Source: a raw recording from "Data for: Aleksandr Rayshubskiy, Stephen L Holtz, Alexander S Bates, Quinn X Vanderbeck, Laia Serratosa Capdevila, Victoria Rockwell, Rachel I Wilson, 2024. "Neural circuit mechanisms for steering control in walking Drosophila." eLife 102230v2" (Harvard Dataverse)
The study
The authors examine steering circuits in walking Drosophila. This deposit holds 177 two-photon trials of the central complex, from four experimental and four control flies. File names suggest that puffs (presumably ATP) were meant to activate P-EN1 neurons through the ATP-gated channel P2X2.

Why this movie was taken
It is one of the control trials, inferred to carry P2X2 without the P-EN1 driver; nobody chose it for its content. The fly is living, inferred tethered on a ball; walking is not shown. Top: green is inferred GCaMP6f (calcium indicator) in E-PG compass neurons; magenta is the red detector, source unknown. Bottom: green dF/F of the same field, black-red-yellow-white for 0 to 1.2, relative to each pixel's 20th percentile. There are 250 frames, 0.2421 s each, covering 0 to 60.5 s. Inferred puffs: 4.7, 13.8, 26.3, 35.3, 44.3, 52.0, 59.7 s; substance, dose and site are unrecorded. Each frame averages 3 volumes of 16 planes (nominal 4 µm step), so depths overlap. Images are smoothed, without motion correction, so brain movement can change dF/F; mottling in dim areas may be noise. Neuropil, orientation and pixel scale are unknown.

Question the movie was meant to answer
Without the P-EN1 driver, how does the green signal behave over time and around the puffs, if it changes at all?

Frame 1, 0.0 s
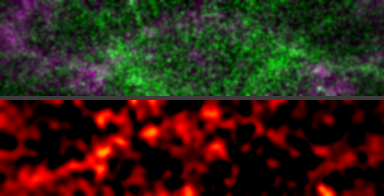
E-PG neurons carry the fly's internal compass. In other work, each E-PG neuron links one wedge of the ellipsoid body to one glomerulus of the protocerebral bridge, and recurrent excitation plus broad inhibition confines activity to a local "bump" that follows heading. The bump appears once in the ellipsoid body and as a matching peak in each half of the bridge. P-EN1 neurons, driven by turning, excite E-PGs one step over and so rotate the bump. Puffed ATP would open P2X2 cation channels in P-EN1 cells and push the compass artificially. Here the P-EN1 driver is presumably absent, so the puffs test what remains: the circuit's own activity, leaky P2X2 expression, or effects of the fluid and pressure.

Before the first inferred puff, E-PG processes already show resting GCaMP fluorescence, diffuse but strongest in two zones flanking a dimmer centre. This probably reflects indicator and neurite density as much as firing. Calcium relative to baseline is only modestly raised, in scattered patches and an oblique streak to one side, with no single compact bump standing out. Some of those patches may be real low-level activity, but photon noise against a low baseline could produce many of them, so heading cannot be read from this frame.

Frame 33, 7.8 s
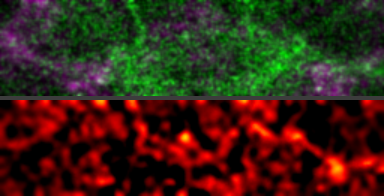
Just after the first inferred puff (4.7 s), E-PG processes at the field edge begin a modest calcium bout that lasts about two and a half seconds. The midline region is quiet at 2.7 and 3.9 s, starts to rise at 4.9 s and stands well above the mottling by 5.1 s. GCaMP dF/F then sags near 6.1 s, peaks again at 6.8 s and is nearly back to rest by 7.8 s. Its centre drifts across the midline meanwhile, from one side at 5.1 s to the other by 6.3 s. GCaMP6f itself releases calcium in roughly 200 ms, although cells may clear calcium more slowly (PMC5472182), so the second peak probably needed renewed firing. The drift is what a slowly moving compass bump would produce, but two neighbouring groups firing in turn would look similar.

Without the P-EN1 driver, possible causes are leaky P2X2, ATP acting on the fly's own receptors, a mechanical or sensory response to the puff, or ordinary compass activity passing through. Movement is a weaker alternative: the streak along a lateral process comes and goes with a brain sway every couple of seconds, whereas the midline rise spans more than one such cycle. One coincidence does not show that the puff caused the bout; later puffs can test it.

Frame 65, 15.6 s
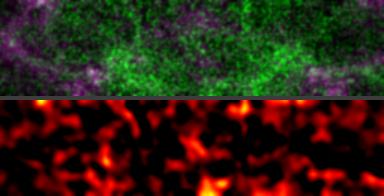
The strongest E-PG calcium rise so far comes about two seconds before the second inferred puff (13.8 s), so that puff cannot have caused it. E-PG processes at the edge of the field, just off the midline, are quiet at 10.4 s, rise far above the mottling at 11.7 s with brighter raw GCaMP, and have mostly faded by 12.9 s. This is close to where the signal rose around the first puff, which weakens the case that the puff drove that earlier event. Probably these neurons fire in short bouts of their own, perhaps as the compass bump visits this part of the neuropil, though no travelling bump can be followed.

Half a second after the puff (14.3 s) the region shows no clear response; a smaller patch appears at 15.6 s. Streaks along the processes change similarly at 10.4 and 15.6 s, suggesting brain movement, so that late patch is doubtful. The 11.7 s rise is harder to dismiss: neighbouring frames with similar streaks lack it.

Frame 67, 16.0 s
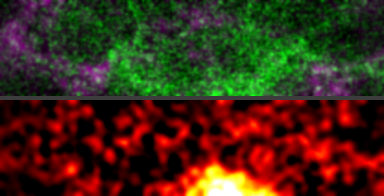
E-PG processes just off the midline, at the edge of the field, enter a strong calcium burst. GCaMP dF/F there is only a weak band at 15.8 s, but by 16.0 s it forms a broad patch reaching the top of the scale (1.2), with brighter raw GCaMP, while the rest of the field stays mottled. A jump within one 0.24 s frame suits GCaMP6f and probably means that many neighbouring processes fired together, as recurrent excitation could produce. The patch doubted at 15.6 s may have been the start of this.

Movement is a weaker explanation: the streak on one side holds nearly the same position at 15.8 and 16.0 s, and the red signal shows no matching rise, although a shift in depth remains possible. The burst comes about 2.2 s after the puff, so slow ATP spread or an indirect response could contribute. The similar rise before that puff, at 11.7 s, makes spontaneous compass activity at least as likely.

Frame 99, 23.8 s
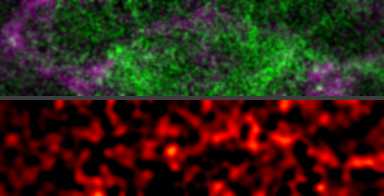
The E-PG network fires on, rests, and then fires again, all without a puff. Processes just off the midline peak at 16.3 s, weaken to under half by 17.3 s, then surge again between 17.5 and 18.0 s. That second peak is too strong to be GCaMP6f decay, so firing was renewed. As it fades at 18.2-18.5 s the activity shifts across the midline, which could be a bump moving on or uneven decay.

After nearly three quiet seconds the same region ignites once more. Calcium rises at 21.4 s, GCaMP dF/F saturates in a broad patch at 21.9 s with brighter raw signal, and the patch is gone by 22.6 s. This burst comes eight seconds after the last puff and more than four before the next, so it is the clearest spontaneous bout yet. The peaks at 6.8, 11.7, 16.3 and 21.9 s are spaced about five seconds apart, as if a bump returned to this part of the neuropil at intervals, though walking is not shown and no full circuit can be followed.

Thin streaks along the lateral process at 18.7 and 19.9 s are better explained by movement than by firing. The region is quiet again by 23.8 s.

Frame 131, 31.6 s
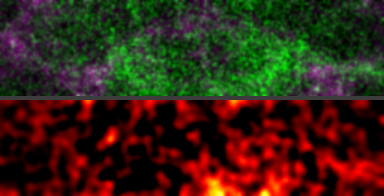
E-PG processes at the field edge fire another strong burst, and it begins just before the puff rather than after it. The midline region is quiet at 25.8 s, but by 26.0 s, about 0.3 s ahead of the inferred 26.3 s puff, GCaMP dF/F already reaches the top of the scale in a compact patch. The patch broadens, dips slightly at 26.2 s and peaks at 26.7-27.0 s with brighter raw signal; it shrinks at 27.2 s and is gone by 27.5 s. The puff therefore cannot have started this bout, provided its inferred time is right. It could have strengthened the later peak, but that peak is no larger than the one at 16.3 s, which followed its puff by two and a half seconds. The burst also arrives about five seconds after the one at 21.9 s, in step with the earlier spacing, which favours compass activity running on its own.

A faint, diffuse rise in one flank at 27.5-28.0 s comes with long bright streaks along the opposite lateral process, so movement may contribute there.

At 31.6 s, more than five seconds after the puff, a weaker rise returns in the midline region after quiet frames and may open another bout.

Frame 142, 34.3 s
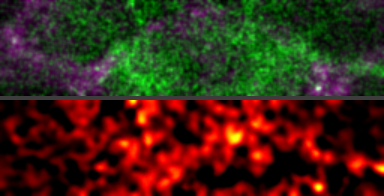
E-PG processes near the midline, at the field edge, fire a strong burst with no puff nearby: it peaks almost six seconds after the 26.3 s puff and ends about two seconds before the next. The weak rise at 31.6 s was its beginning. By 32.1 s GCaMP dF/F saturates across a broad patch, with brighter raw signal; it stays strong to 32.8 s, weakens at 33.0 s and is gone by 33.3 s. A plateau of most of a second, longer than GCaMP6f needs to decay, probably means that firing was sustained before it stopped.

Movement contributes elsewhere, as in the thin streak along one flank at 32.1 and 32.6 s, but that streak has faded by 33.0 s while the patch remains. The burst therefore strengthens the case for spontaneous activity, perhaps bump visits, and it again follows its predecessor by five to six seconds.

Small patches farther from the field edge at 33.8 and 34.3 s differ in position and follow a quiet frame. They could be activity that has moved on, but noise or a shift in depth is as likely.

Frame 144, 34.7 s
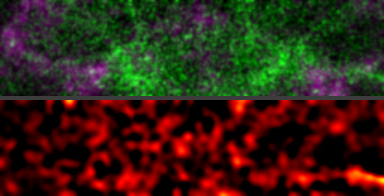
The E-PG network is essentially at rest, with no sustained bout in view about 0.6 s before the 35.3 s puff. The small GCaMP dF/F patch between the flanking zones at 34.3 s has weakened to the level of its neighbours by 34.5 s and is lost in the mottling by 34.7 s. A loose cluster over one flanking zone at 34.5 s is equally short-lived. Neither forms a peak that moves stepwise through neighbouring processes, as a travelling bump should, so the idea that the 32.1 s burst had moved on now looks weaker; noise or a change in depth is more likely.

The lateral process on one side shows a longer, brighter streak at 34.7 s. Its thin outline, together with small shifts in the red-detector structures, suggests brain movement rather than firing. The region near the midline that burst before has only a small, weak patch, leaving a fairly quiet baseline for the next puff.

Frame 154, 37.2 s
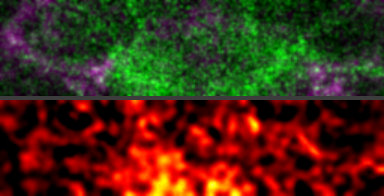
E-PG processes along the field edge fire twice after the 35.3 s puff: a brief, modest rise, then a broader and stronger one. The area is quiet at 35.2 s and still has no strong patch at 35.5 s. GCaMP dF/F rises just off the midline by 36.0 s, largely fades by 36.4 s and is near baseline at 36.7 s. By 37.2 s calcium is high on both sides of the midline, strongest toward one flanking zone, with brighter raw GCaMP.

The quiet gap argues against one slow wave and suggests separate bouts, probably recurrent excitation re-igniting. The stronger bout comes about five seconds after the 32.3 s peak, as expected if earlier activity simply recurs. The peak's shift across the midline could reflect a moving bump, but no intermediate steps show it.

Varying delays after puffs, and similar bursts without them, make a fixed, direct ATP response unlikely; a slower or indirect effect remains possible. Changing lateral streaks keep movement in play, particularly at 36.0 s, but a depth shift less easily explains the broad rise at 37.2 s, which has no matching red increase.

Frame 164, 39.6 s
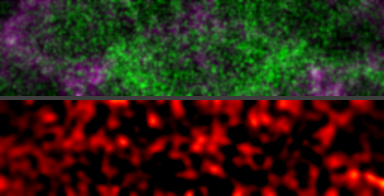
The E-PG burst concentrates abruptly on one side of the midline, then dies away. At 37.2 s calcium is high on both sides. By 37.4 s, one frame later, GCaMP dF/F saturates across a broad patch in one flanking zone with clearly brighter raw signal, while the other side has fallen to near baseline. This resembles the competition expected from recurrent excitation plus broad inhibition, but inhibition is not seen directly. The surviving peak weakens through 37.7, 37.9 and 38.4 s, drifting slightly outward within the flanking zone, and is gone by 38.9 s. Lasting over a second, it probably needed continued firing. The small drift could be a moving bump or simply uneven decay.

A smaller rise in that flanking zone at 39.1 s is gone by 39.6 s. The streak along the opposite lateral process suggests movement, but it looks similar at 38.9 s without the patch, so a brief firing bout remains plausible. The field is quiet again 4.3 s after the puff, showing no sustained response.

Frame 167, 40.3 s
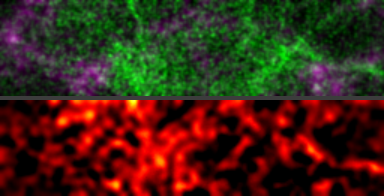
E-PG processes in one flanking zone may be starting a weak, diffuse calcium rise, but a change in the depth being sampled is at least as likely. The zone is mottled and near rest at 39.6 and 39.8 s. GCaMP dF/F lifts slightly at 40.1 s and more broadly by 40.3 s, with somewhat brighter raw signal, yet it stays well below the saturating bursts near the midline. A spread-out, moderate rise does not look like a compact bump; if real, it is probably low-level firing shared by many processes.

The fine anatomy favours movement. A thin neurite at the field edge sharpens at 40.1 and 40.3 s, and the small peak there lies on it. The opposite flanking zone and its lateral process also become crisper, with streaks following their outlines. Brain tissue has therefore probably shifted, bringing denser neurites into view. The rise comes five seconds after the last puff and four before the next, so neither is an obvious trigger.

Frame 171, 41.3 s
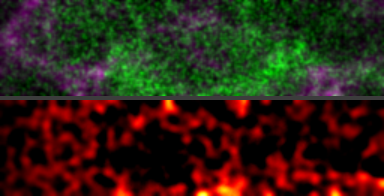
The weak calcium signal in one flanking zone ends without becoming a burst, while E-PG processes at the field edge near the midline may be starting a new bout. GCaMP dF/F in the flank stays moderate and patchy through 40.8 s, weakens at 41.1 s and is near baseline over its inner part by 41.3 s. It never forms a compact, moving peak. As it falls, the thin neurite and opposite lateral process blur and the red-detector structures change shape, so much of the rise and fall probably reflects a shift in depth, as suspected at 40.3 s.

At 41.3 s a brighter patch appears just off the midline, with some extra raw GCaMP. Renewed firing is possible, but smaller bright spots strung along the same edge suggest that movement has brought brighter tissue into view. Six seconds after the last puff and three before the next, this change has no obvious puff trigger.

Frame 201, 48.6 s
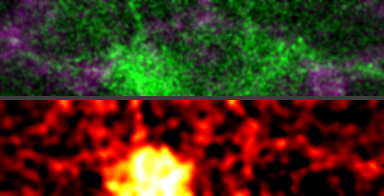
E-PG processes fire two strong bouts here, one ending before the 44.3 s puff and one starting 4.3 s after it. The patch seen at 41.3 s grows into a full burst: GCaMP dF/F saturates just off the midline at 41.5 s, peaks at 41.8-42.0 s with brighter raw signal, broadens across the midline at 42.5 s, lies on the side of one flank at 42.8 s and is gone by 43.7 s. That stepwise shift, larger than any movement of the anatomy, suits a compass bump sliding over. No response appears at 44.5-45.0 s, just after the puff.

Between 45.5 and 46.3 s that flank shows a modest rise, but the brain makes its largest sideways shift of the interval then, so movement may explain it. The flank is at or slightly below rest from 46.7 to 48.4 s, which could be inhibition or displaced tissue.

At 48.6 s the flank ignites within one frame: GCaMP dF/F saturates in a rounded patch reaching the field edge, with clearly brighter raw signal, while the opposite flank stays near baseline. Such one-sided concentration fits recurrent excitation held in check by broad inhibition. A thin neurite above the patch is visible, as it was at 43.7 and 44.9 s without the patch, and the red detector does not brighten, so firing is the better explanation. A direct puff effect is again unsupported.

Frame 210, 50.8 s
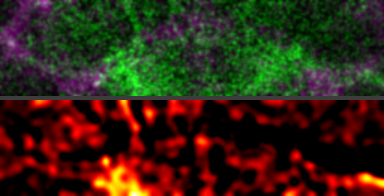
The E-PG bout in one flanking zone strengthens, persists for about two seconds, then subsides before the 52.0 s puff. GCaMP dF/F saturates most broadly at 49.1 s, keeps a saturated core at the field edge through 49.6 s, shrinks by 50.1 s and is mostly gone by 50.5 s. GCaMP6f decay alone is too fast for this, so these neurons probably kept firing, sustained by recurrent excitation, before their drive tapered. The opposite flank stays near baseline, so the activity remains one-sided, as expected for a bump held in by broad inhibition.

As it fades, the peak shifts outward, away from the midline, by more than the thin neurite above it moves. That could be a bump moving to neighbouring processes or uneven decay. The small outer patch at 50.8 s is less certain: the neurite and opposite lateral process, blurred at 50.5 s, sharpen with it, suggesting a depth shift. This lingering signal leaves an imperfect baseline for the next puff.

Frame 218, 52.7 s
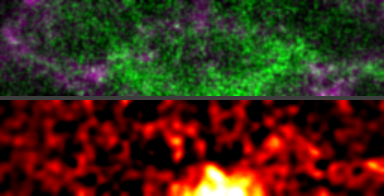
E-PG activity leaves one flanking zone and re-forms near the midline, the best candidate so far for a travelling compass bump. The GCaMP dF/F peak lies in the flank at 50.8 s, is weaker and closer to the midline at 51.0 s, and closer still at 51.5 s. It breaks into small patches at 51.8 s, then a modest rise appears just across the midline at 52.0 s and saturates by 52.5 and 52.7 s, with brighter raw signal, while the first flank stays low. Recurrent excitation at the new site and broad inhibition of the old one would produce this handover, but the dim gap also allows two separate bouts.

The peak moves much farther than the thin neurite, although blurring at 51.5 s leaves a depth change possible. Because activity carries on from 50.8 s, that patch now looks more like firing than movement. The puff at 52.0 s coincides with the new rise and could have boosted it, but the inward shift had begun beforehand.

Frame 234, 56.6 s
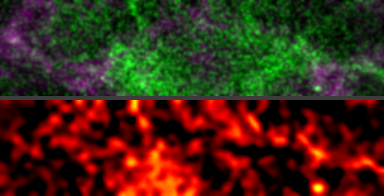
E-PG activity slides back over the midline toward the flank it had left, and then fades to a low level. The saturated GCaMP dF/F peak just across the midline is still strong at 53.0 s. At 53.2 s activity is weaker and spread over both sides, and by 53.5 s a smaller, still strong peak sits on the first flank's side, weakening at 53.7 s. With this intermediate step, a compass bump swinging back is now more likely than two unrelated bouts, with recurrent excitation building the new peak and broad inhibition clearing the old. One group falling while another rises would still look similar at this frame rate. The displacement far exceeds any shift in the surrounding anatomy.

The strong peak is gone by 53.9 s, but the first flank does not fully settle. Its calcium stays modestly and diffusely raised through 54-56 s while the midline region returns to rest, and a broader, moderate rise follows at 56.4-56.6 s. Because this lasts through more than one cycle of brain sway, low-level firing probably contributes, although sharper neurites at 56.6 s mean that a slow shift in depth could add to it. No response is sustained near the midline after the 52.0 s puff.

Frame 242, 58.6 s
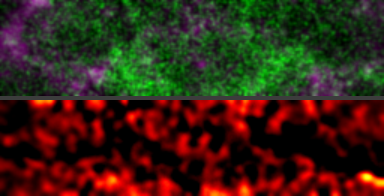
E-PG processes in the first flank sustain a moderate firing bout for about a second on top of their low-level activity, then fall quiet before the 59.7 s puff. The GCaMP dF/F rise seen at 56.6 s persists at 56.9 s and is more compact and strongest at 57.3 s, with bright raw signal, while the opposite flank stays low. The opposite lateral process blurs at 57.3 s, yet the patch holds. At 57.6 s that process sharpens as the patch breaks up, and at 57.8 s the thin neurite is crisp without it. The patch does not follow the sharpness of the anatomy, so firing probably dominates.

As the flank fades, a small peak remains nearer the midline at 57.6 s and lingers weakly to about 58.1 s. It could be the bump moving inward, but it never builds, so uneven decay is as likely. By 58.3 s the field is near rest. Low patches along the field edge at 58.6 s accompany a change in tissue position, suggesting movement, and leave a mostly quiet baseline.

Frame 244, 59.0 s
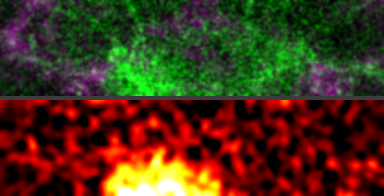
E-PG processes ignite a strong, broad burst about 0.7 s before the 59.7 s puff, so that puff cannot be its cause. From near-rest at 58.6 s, GCaMP dF/F climbs through a diffuse rise at 58.8 s to a saturated core at 59.0 s, reaching from the inner part of the first flank to about the midline, with brighter raw signal. Growth in place over two frames suggests that firing recruited neighbouring processes, as recurrent excitation would. The opposite flank stays mottled and low, consistent with broad inhibition, though inhibition is not seen directly.

Some movement is likely: the opposite lateral streak fades and the thin neurite sharpens. Yet that neurite was crisp without a patch at 57.8 s, and the red detector shows no matching rise, so firing is the better explanation. The "mostly quiet baseline" I described at 58.6 s no longer holds: the final puff will probably meet an active network or its decay.

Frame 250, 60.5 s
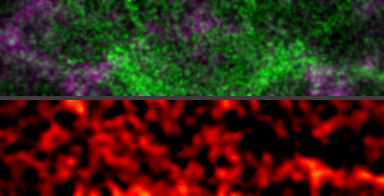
The E-PG burst peaks and collapses in place, its decline already under way when the final puff arrives at 59.7 s. GCaMP dF/F saturates most strongly at 59.3 s; the patch has narrowed by 59.5 s, weakens through 59.8 and 60.0 s, and is near rest at 60.5 s. This rounded rise and fall suggests that recurrent firing peaked and then lost drive, rather than a bump travelling onward. The puff neither started the bout nor visibly prolonged it.

A modest band along the field edge toward the midline at 60.3 s could be brief renewed firing, but it is gone one frame later, and neurites sharpening along the opposite flank point to brain movement. With only 0.8 s recorded after the puff, a delayed response cannot be excluded.

Across the trial, E-PG bouts recur with and without puffs and at no fixed delay. Up to about 42 s they come roughly every five seconds although the puffs are irregularly spaced, and the burst closest to a puff, at 26 s, began just before it. Spontaneous compass activity is therefore the likeliest main source; a small or occasional puff effect, as at 4.7 or 52.0 s, cannot be excluded.

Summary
E-PG neurons hold the fly's heading as a local bump of activity, kept compact, in other work, by recurrent excitation and broad inhibition; P-EN1 neurons move it during turns. Here E-PG processes mostly rested near baseline, with repeated calcium bouts at the field edge. A modest bout (4.9–7.3 s) was followed by strong ones peaking just off the midline at 11.7, 16.3 (with a second surge near 17.9), 21.9, 26.7 and about 32.3 s. A broad rise at 37.2 s became one-sided, saturating in one flank at 37.4 s. A midline burst at 41.3–42.5 s slid toward that flank by 42.8 s. The flank fired strongly at 48.6–50.1 s; activity then moved across the midline by 52.5 s and back by 53.5 s. Weak flank activity lasted until about 57.5 s, and a final burst ran from 58.8 to 60.0 s. Brain sway explains the thin streaks, but sideways and vertical tissue shifts hardly correlate with the bouts; depth changes could not be measured.

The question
Largely answered. Without the P-EN1 driver, E-PG calcium changes often, but without a reliable link to puffs. A rise begins within about 0.7 s after three of seven puffs (4.7, 35.3 and 52.0 s), and the second of these is small. The 26.3 s puff fell on a burst that had already begun at 26.0 s, no clear response directly follows 13.8 or 44.3 s, and the last burst was declining by 59.7 s. Strong bouts at 11.7, 21.9, 32.3, 48.6 and 59.0 s have no closely preceding puff. The average change after puffs is no larger than chance alignment often gives, whereas the same measurement detects a clear rise after all three puffs in one trial with P2X2 in P-EN1 neurons. Seven puffs, unknown walking and inferred puff times still allow a small or occasional effect.

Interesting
1. Bouts recur about every five seconds (4.4–5.6 s) from 6.8 to 41.8 s, despite irregular puffs, and another trial from this fly shows bursts about every seven seconds. A bump repeatedly passing this part of the neuropil, as during turning, would do this; so would a rhythm in arousal. I am confident of the spacing, not of the cause. Test: compare burst times with ball rotation.

2. Activity hands over across the midline at 37.2–37.4, 42.5–42.8 and 52.5–53.5 s, one site falling as another rises, with both active in an intermediate frame each time. A moving bump is plausible, though groups competing in turn could look the same. Confidence is moderate. Test: image the whole neuropil, motion-corrected, and ask whether peak position follows turning.

3. The field is nearly quiet between bouts, whereas the heading signal persists even in a fly standing in darkness (PMC9477501). Bouts are cut off by the field edge, so the bump may simply lie outside the view; its strength may also change with behaviour. I am confident of the quiet periods, not of the cause. Test: measure total E-PG activity across all wedges or glomeruli against walking speed.

